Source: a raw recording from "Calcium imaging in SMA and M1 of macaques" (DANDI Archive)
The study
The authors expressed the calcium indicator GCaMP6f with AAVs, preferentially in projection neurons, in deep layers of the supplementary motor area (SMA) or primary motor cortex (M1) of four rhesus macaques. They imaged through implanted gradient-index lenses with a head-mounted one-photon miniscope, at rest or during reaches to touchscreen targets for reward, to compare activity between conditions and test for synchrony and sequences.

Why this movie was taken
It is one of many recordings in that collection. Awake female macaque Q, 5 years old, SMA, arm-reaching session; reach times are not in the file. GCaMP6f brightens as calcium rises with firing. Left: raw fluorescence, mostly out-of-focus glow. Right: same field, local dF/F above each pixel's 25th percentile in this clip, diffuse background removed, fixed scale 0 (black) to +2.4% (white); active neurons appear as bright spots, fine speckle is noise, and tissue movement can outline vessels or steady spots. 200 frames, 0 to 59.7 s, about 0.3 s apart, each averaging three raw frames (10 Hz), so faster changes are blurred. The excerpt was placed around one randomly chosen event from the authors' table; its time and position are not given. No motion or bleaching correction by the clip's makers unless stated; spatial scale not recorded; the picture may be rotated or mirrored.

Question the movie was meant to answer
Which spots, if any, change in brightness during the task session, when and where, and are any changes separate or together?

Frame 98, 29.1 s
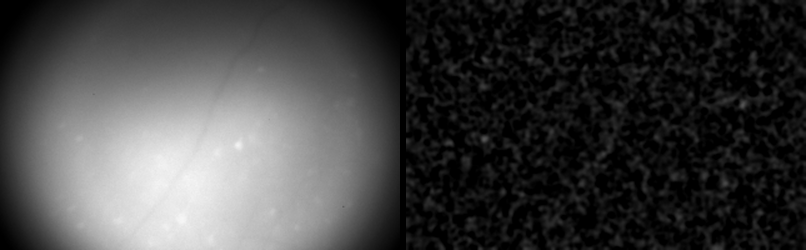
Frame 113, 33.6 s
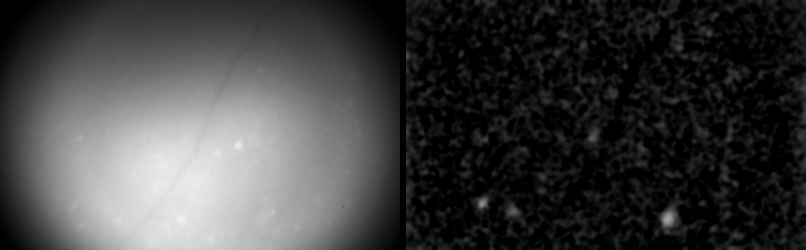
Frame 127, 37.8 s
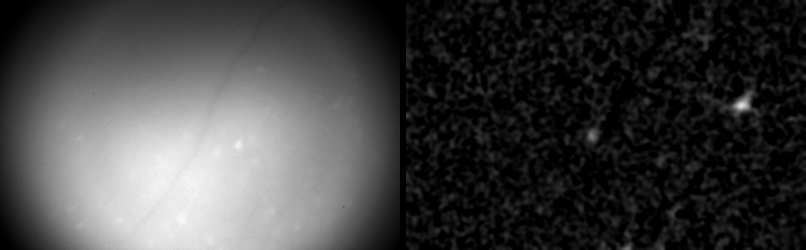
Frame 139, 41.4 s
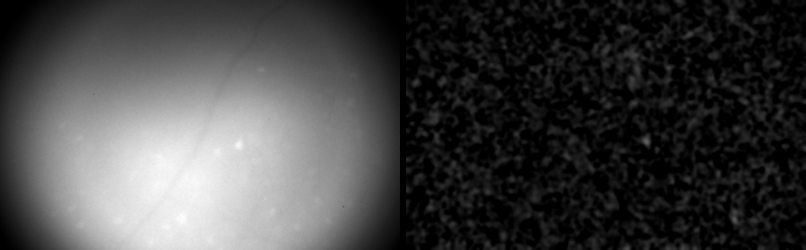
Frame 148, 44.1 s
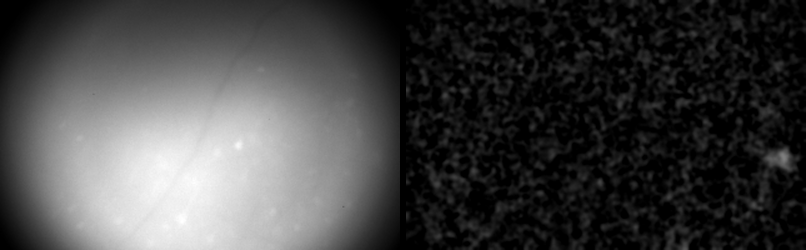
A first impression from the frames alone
The same three neurons rise together four times while most of the field stays on its own schedule. Seen: all three rose within about 0.6 s of one another near 26, 38, 46.8 and 53 s, most strongly at 46.8 s. Many other cells did not join. The earlier shuffle (notes) found overlap this strong in about 1 of 2,000, allowing for choosing the best trio. Inference: a common input, or a wider ensemble of which only these cells are in focus, recruits them. Frames 0.3 s apart cannot show synchronous spikes or connections.

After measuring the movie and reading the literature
Three brain cells brighten together four times
In one minute of a monkey's reaching session, the same three motor-area neurons brightened together four times, three of them during the largest jumps of the background glow, which suggests (but does not prove) that all were driven by the same wider events.

The decisive test, alignment to reaches and rewards over the whole session, could not be run: the file has no reach times and I had one minute.

What is seen: three neurons in deep SMA of macaque Q, one of them cut by the bottom border, brighten together four times, near 26, 38, 46.8 and 53 s. Half-rise times agree within about 0.35 s, the limit of 0.3 s frames. This is 4 of 7, 4 of 8 and 4 of 5 of the cells' onsets; they also fire apart. Shuffling onsets, allowing for the best trio, gives this rarely (1 in 40,000 to 12 in 20,000 by tolerance) and does so at three onset thresholds, though the strictest loses the 53 s event. Whole-trace correlation does not single out the trio (p=0.45).

Processing is an unlikely cause. The band-pass and 25th-percentile baseline made the right panel, but the rises are also in raw fluorescence minus a local ring, with negligible shift and an unchanged steady spot. Averaging three raw frames blurs timing, so finer order is unknown. The excerpt was placed around an event in the authors' table and may not represent the session. The 8-bit display clips the largest event.

The added point is that the diffuse glow also jumps. Three of the four joint rises lie on three of its five largest rises. Cells 10, 18 and 19 join 5, 4 and 3 of those five; no other cell joins more than two, though eight cell-joins by others do occur, so the rest of the field is not silent. I favour, at about even odds, shared events that recruit these cells and the glow together. Evidence against: after correcting for the cells tested, only cell 10 is clearly glow-coupled (p=0.045), 19 is borderline (0.054), 18 is not (0.18); 8 of 20 trio onsets lie off the five large rises; the 26 s event sits on a small one; and correlations of 0.40 to 0.70 survive glow regression. So the first reader's refutation by glow regression was not met, and a more specific shared input stays open. Cause and mechanism are untested, including whether the glow is neuronal.

No other movie showed such a trio (0 of 5), but power was low, one was untestable, and the same cells could not be located in the other macaque Q clips.

The source paper already reports pairwise coactivation in these recordings. Cells that follow the population beside cells that do not are known in rat motor and macaque visual cortex. What remains is one small example of a known kind.

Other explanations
1. More specific ensemble or common input beyond field-wide drive (about 25%). For: the 26 s event on a small glow rise, and residual correlations 0.40-0.70. Against: three of four joint rises on large glow rises, frequent separate firing, a trio chosen after looking.
2. Each cell independently tuned to the same reach or reward (about 18%). The paper reports 34% (43/129) of macaque Q cells task-modulated. Untestable here.
3. Chance after choosing the trio (about 4%). Event shuffles make it unlikely at three thresholds, but trace correlation does not support the trio.
4. Motion, focus, lamp change or filter leakage (about 3%). Against: negligible shift, unchanged steady spot, raw-minus-ring traces show the rises, and the largest glow jump goes with a weaker trio response. Lamp or blood-volume contributions to the glow itself are not excluded.

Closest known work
Nearest: PMC12192352 (opened), the same recordings, with pairwise coactivation of SMA cells tested by circular shifts. Left as new: one recurring trio and its partial overlap with background glow.
PMC6450901 (opened, passages): rat motor cortex neurons with high and low population coupling coexist, and strongly coupled ones are not involved with body movement. Differs in species and spikes.
PMC13171287 (opened, passages): macaque V1/V4 choristers follow local ON-OFF states more than soloists. Differs in area and method.
PMC9620742 (opened, passages): mouse layer 5B cells mostly share movement-invariant responses, which could produce joint rises. Differs in species.
PMC8329299 (opened, passages): short review of macaque motor cortex imaging; nothing on such a trio in those passages.

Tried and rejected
- Trace-correlation best-trio test: not significant (p=0.45).
- Claim that all three cells are glow-coupled: holds only uncorrected; 1 of 3 survives familywise correction at the main threshold.
- Claim that other cells stay dark at glow rises: wrong. 2 and 9 join at 38.1 s, 6 and 14 at 46.8 s, 13 and 22 at 53.1 s, 1 and 2 at 13.8 s.
- Claim that at least two trio members join every top-five rise: wrong at ±0.6 s (4 of 5).
- Motion, focus, duplicated frames: nothing found.
- Registering macaque Q fields: matches weak and inconsistent.
- Lamp versus neuropil origin of glow: inconclusive (gamma direction and black offset uncertain).
- Glow coupling in the other five movies: pooled p 0.07, 0.30, 0.16, 0.07, 0.92; one macaque U cell p=0.033 uncorrected.

